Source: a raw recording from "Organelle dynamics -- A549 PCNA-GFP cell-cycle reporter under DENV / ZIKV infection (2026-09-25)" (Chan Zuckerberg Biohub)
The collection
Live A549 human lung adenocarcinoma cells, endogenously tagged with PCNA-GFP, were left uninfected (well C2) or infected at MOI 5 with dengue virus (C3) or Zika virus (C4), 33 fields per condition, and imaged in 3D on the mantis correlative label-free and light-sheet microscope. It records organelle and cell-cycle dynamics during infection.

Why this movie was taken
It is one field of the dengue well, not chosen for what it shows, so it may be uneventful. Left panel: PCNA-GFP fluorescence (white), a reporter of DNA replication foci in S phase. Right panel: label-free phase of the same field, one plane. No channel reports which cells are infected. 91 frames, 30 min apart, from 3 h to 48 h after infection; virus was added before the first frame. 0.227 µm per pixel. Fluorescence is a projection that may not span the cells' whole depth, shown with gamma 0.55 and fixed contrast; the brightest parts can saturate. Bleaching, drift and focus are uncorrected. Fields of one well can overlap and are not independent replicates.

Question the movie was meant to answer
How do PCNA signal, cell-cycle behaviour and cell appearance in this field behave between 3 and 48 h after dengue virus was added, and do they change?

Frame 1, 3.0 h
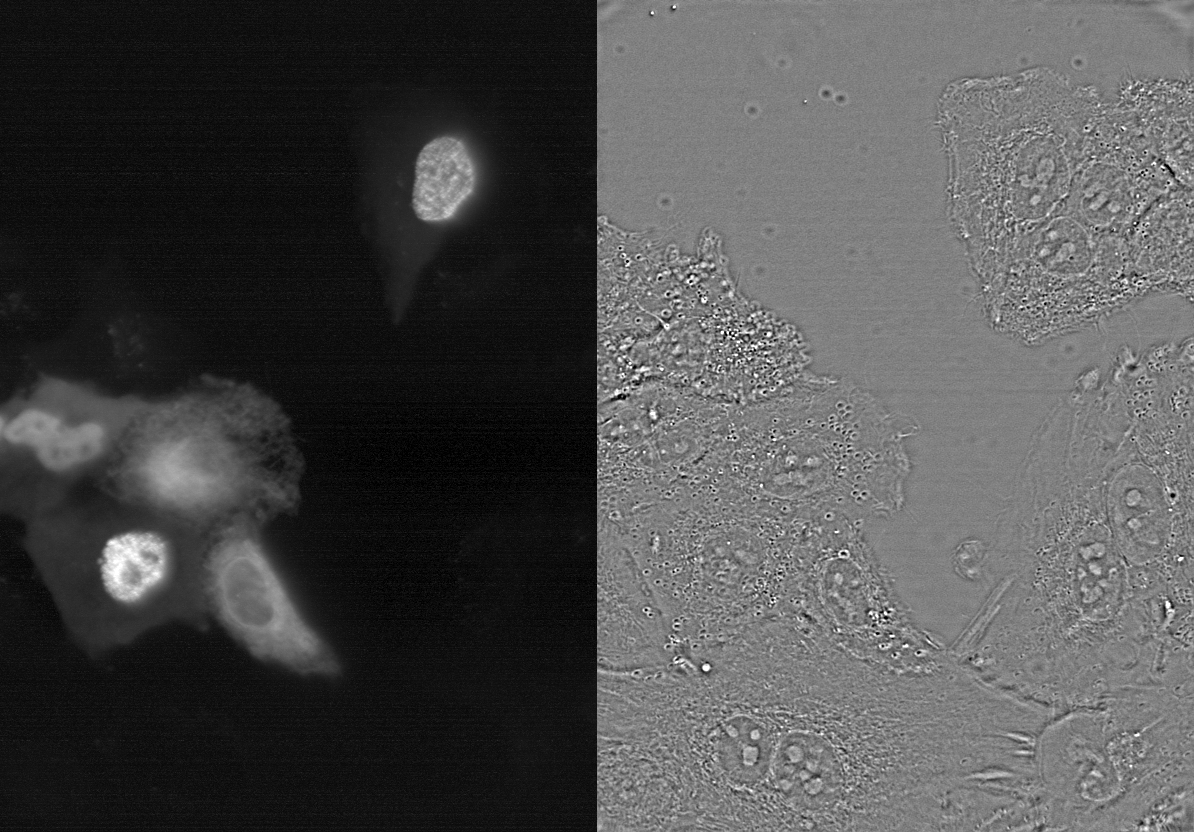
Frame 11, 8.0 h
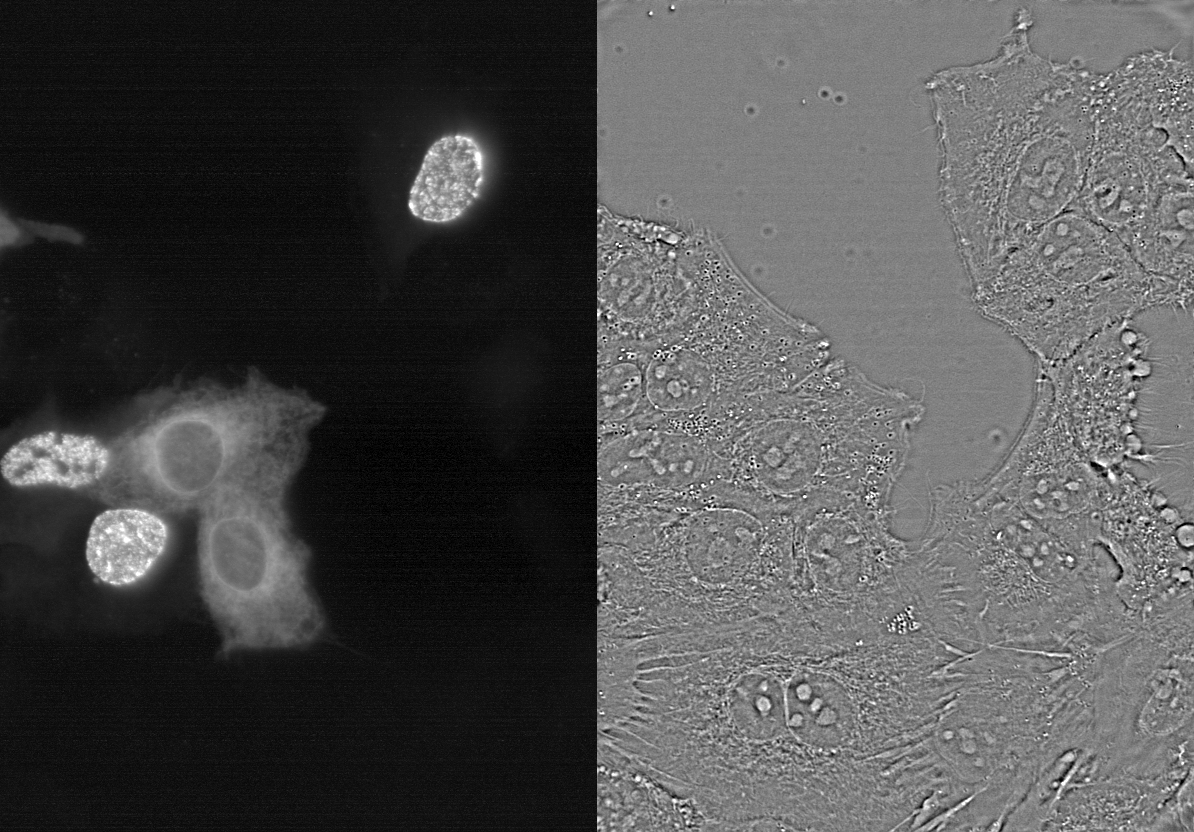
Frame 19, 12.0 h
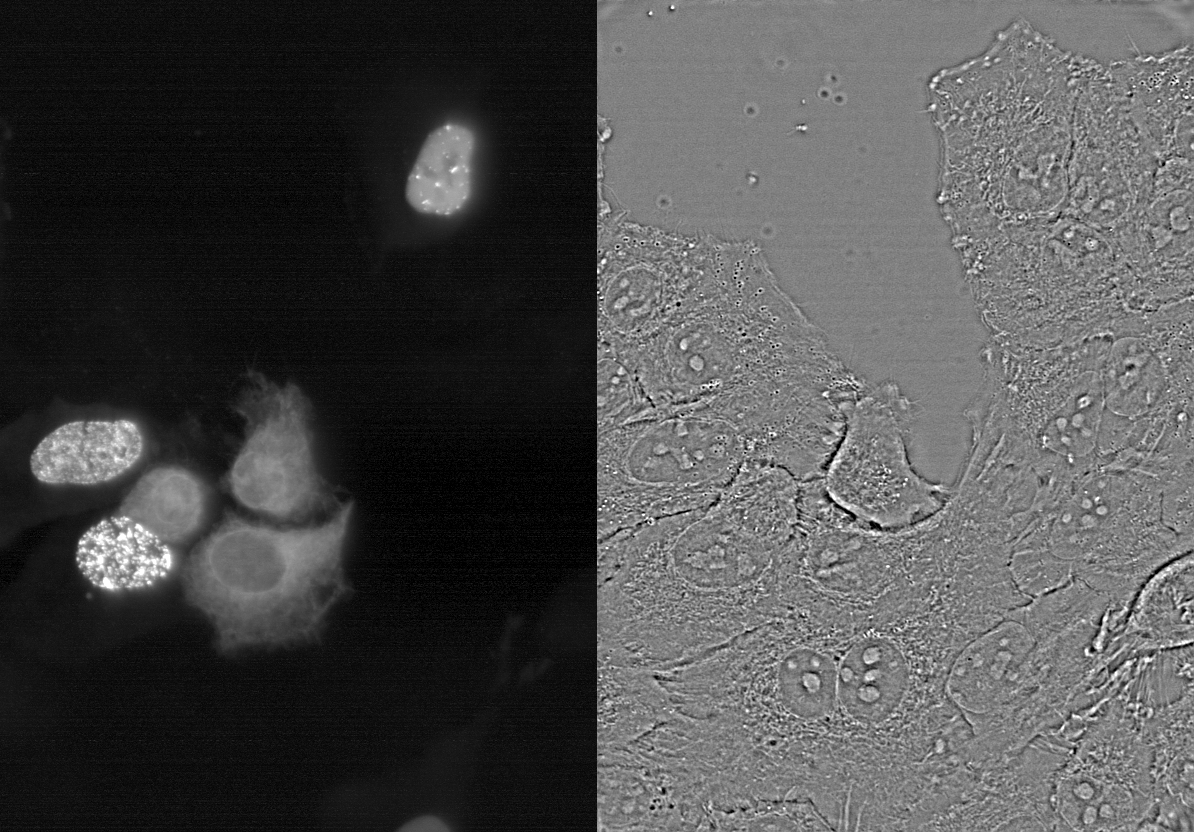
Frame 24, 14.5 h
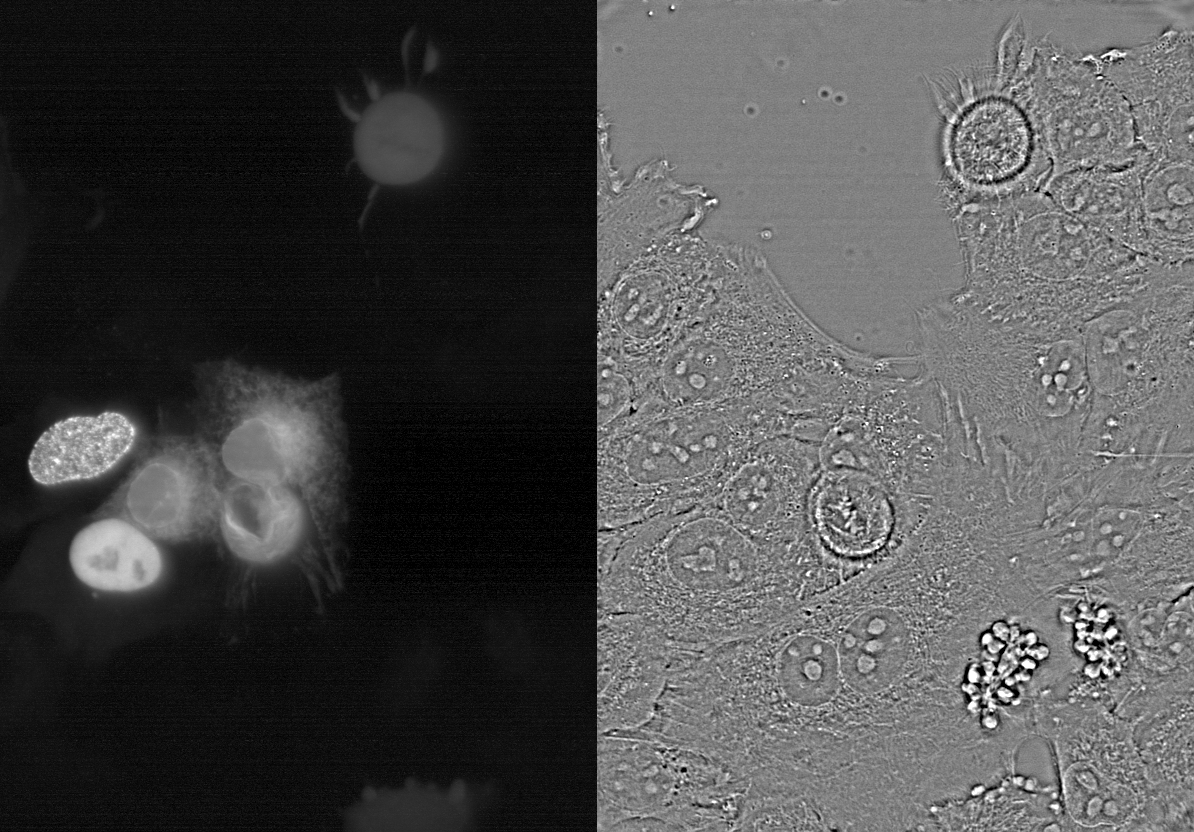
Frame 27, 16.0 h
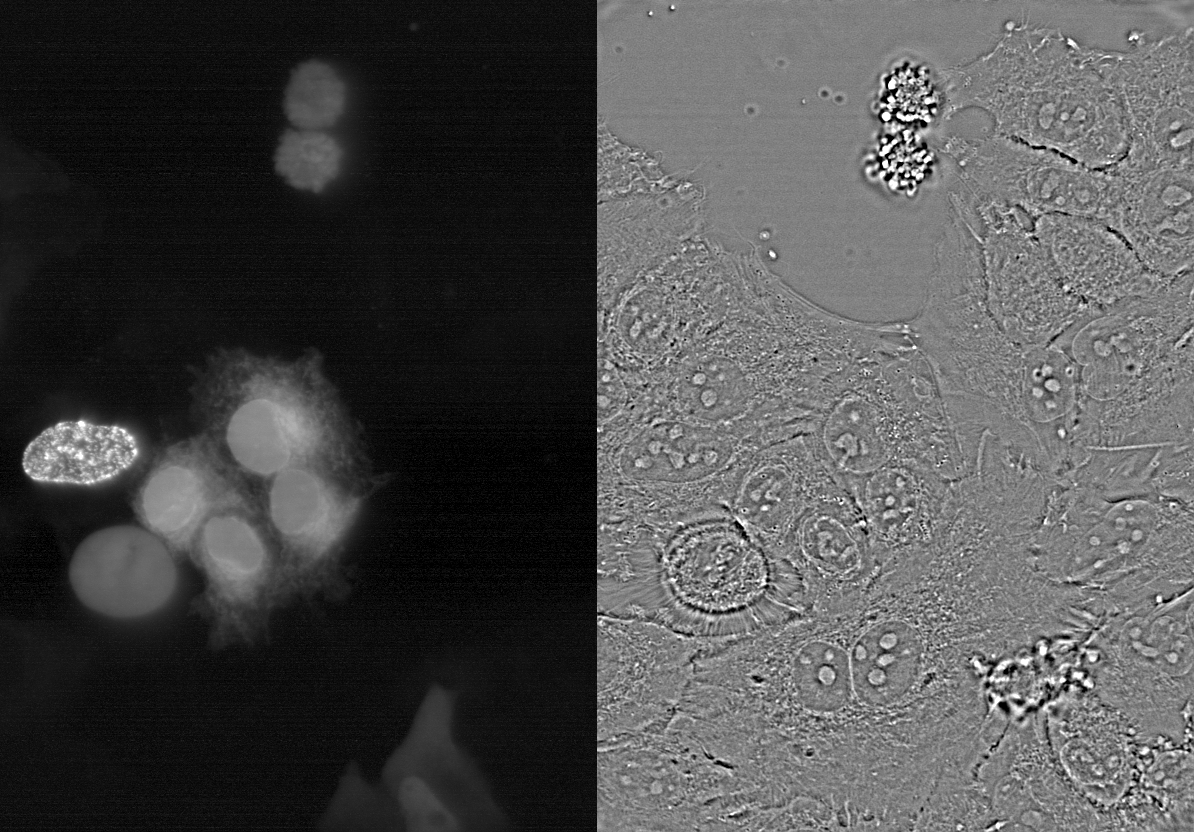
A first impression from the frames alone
GFP moves from an ER/nuclear-envelope pattern to a smooth nuclear pool in two lineages at once, without replication foci. Seen: GFP is reticular with nuclear rims at 3-10 h. It fills the nuclei from about 14-16 h and is almost wholly nuclear by 27 h, while the reticular cytoplasmic signal fades. All four daughters shift together although their mothers divided about 3 h apart. In the later-dividing mother the nucleus already looks less dark at 12-13 h, before its mitosis, so envelope breakdown alone does not explain the shift. Foci and clear nucleolar gaps are absent, so this is probably not the PCNA tag. Known: flavivirus protease reporters are anchored at the ER and enter nuclei after cleavage. Inference: these may be admixed reporter cells reporting active dengue protease, which would mark infected cells in a field thought to have no infection marker.

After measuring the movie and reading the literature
Stray green cells, possibly reporting dengue infection
In one dengue-treated field, two neighbouring cells carry a green protein that does not behave like the expected replication marker: it starts on an internal membrane and fills the nuclei of all four of their daughters between about 14 and 25 h, as a known dengue-protease sensor would, but no such cell was seen without virus, so the cause is untested.

The decisive test is missing. No comparable cell was found in three uninfected fields, one other dengue field or one Zika field (0 of 5 movies), and no inhibitor, stain or construct record is available. The cause is therefore inferred, from one cluster that may be clonal.

What is seen is clear. PCNA-GFP should sit in the nucleus and form foci in S phase. Two neighbouring cells instead show a reticulum with a nuclear rim around a darker nucleus. They divide at 11.5 and 14.5 h, and all four daughters then fill their nuclei with smooth GFP.

After undoing the display gamma, nuclear GFP in daughter A2 rises from 0.21 at 13.5 h to 0.70 at 25 h, while cytoplasm falls from 0.25 to 0.06. The other three nuclei brighten too. Not all of this is transfer: from 13.5 to 17 h the cluster box gains about 31% and A2's cytoplasm barely falls. From 17 to 27 h the total is nearly steady while cytoplasm empties, which does look like relocation. Texture is 0.013-0.020 in four of four daughters, against 0.13-0.15 in two PCNA nuclei, so replication foci are absent over 15-33 h. Nucleolar contrast is less decisive, since some PCNA nuclei overlap. The reported pre-mitotic rise in the later mother does not hold up.

A clue the first report lacked is mitosis. In two of two first mitoses GFP lies on membranes and avoids the cell centre (CV about 0.3, partly inflated by the cell edge). In two of two second mitoses it is uniform (0.04-0.06) and returns to daughter nuclei within about an hour. The protein thus seems to lose a membrane tether. A partial-depth projection could distort ratios as cells round, but it does not readily produce this switch or an empty cytoplasm.

FlavER, the nearest paper opened, behaves this way after dengue: onset about 8 h, half-maximum about 14 h, nothing in mock (PMC9640912); a later version starts at about 12 h. My best explanation is admixed reporter cells cut by dengue protease, about 0.6. Host release of an ER-tethered GFP is the main rival, about 0.2. The record names no such construct.

The principle is known. What remains is conditional: two of these four daughters divided again, at 33.5 and about 40 h, after their nuclei had filled. The practical point needs no mechanism: these cells do not report PCNA normally and should be left out of cell-cycle analysis of this field. The same cells with and without virus, plus construct records, would settle the cause.

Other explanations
1. Host-driven release of an ER-tethered GFP (regulated or nonspecific proteolysis, ER stress), about 0.2. For: would look identical. Against: only the match of timing and completeness with dengue reporters. Not excluded.
2. Time- or division-linked change of an unrelated construct, including new synthesis of a nuclear form while the ER form decays, about 0.1. For: both mothers divide near the shift; total signal rises about 31% from 13.5 to 17 h. Against: the change continues through about 10 h of interphase in A2.
3. The PCNA tag itself, mis-integrated or mislocalised in one clone, about 0.05. For: same channel; nucleolar contrast overlaps some PCNA nuclei. Against: reticulum and rim from the first frames, no foci in 4 of 4 daughters.
4. Projection, focus, display or overlap artefact, about 0.04. A projection that does not span the cell can change N/C as cells round or flatten, and it makes A unreadable before 7 h. It could explain part of the early rise and the fluctuations in B. It does not readily explain cytoplasm falling to 0.05 with sharp unsaturated nuclei, or the mitotic switch; bleaching would dim the nuclei. Averaging and excerpting do not apply: every frame of the file was available. No spliced-frame test was run.
5. Envelope breakdown alone, about 0.01. Against: A2's nucleus is at 0.20 at 13 h, after mitosis, and fills later.

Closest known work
Nearest opened: PMC9640912, FlavER: ER-anchored GFP-NLS released by DENV protease in live U2OS cells; onset about 8 h, half-maximum about 14 h, no change in mock. Same: the ER-to-nucleus move at similar hours. Differs: a designed, validated dual-colour reporter filmed for 20 h. What is left here: reporter-like cells unlisted in a PCNA dataset, and the mitotic membrane-bound to soluble switch with second divisions; the passages I read do not follow division, but I did not read either paper in full.
PMC12336820 (opened in passages): FlavER derivatives in DENV-infected U2OS; nuclear signal from about 12 h, kinetics depend on the cleavage motif.
PMC5697845 (abstract only): NS3-dependent nuclear entry of NLS-Cre in BHK-21; recombination readout.
PMC11203561 (abstract only): ER-to-nucleus sensor for SARS-CoV-2 PLpro.
PMC7600424 (abstract only): enterovirus reporter of the same design family.

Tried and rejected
Rejected: the pre-mitotic nuclear rise in mother B. Withdrawn from my first draft: that relocation dominates the whole rise, because total signal climbs about 31% from 13.5 to 17 h while A2's cytoplasm hardly falls; and that nucleolar contrast separates the cluster from all PCNA nuclei, because the values overlap. A's N/C of 2.5-2.1 at 3-5.5 h is an out-of-focus layer. N/C of B1/B2 is not used. The first script failed on an import and was rerun. Dim cells in other movies at gain 3-4, including one rim-like cell in uninfected C2_0341 that stays dim and fades by about 18 h, are near background and are not counted as repeats or as the needed control. A third control was opened, so no further C3 field could be.

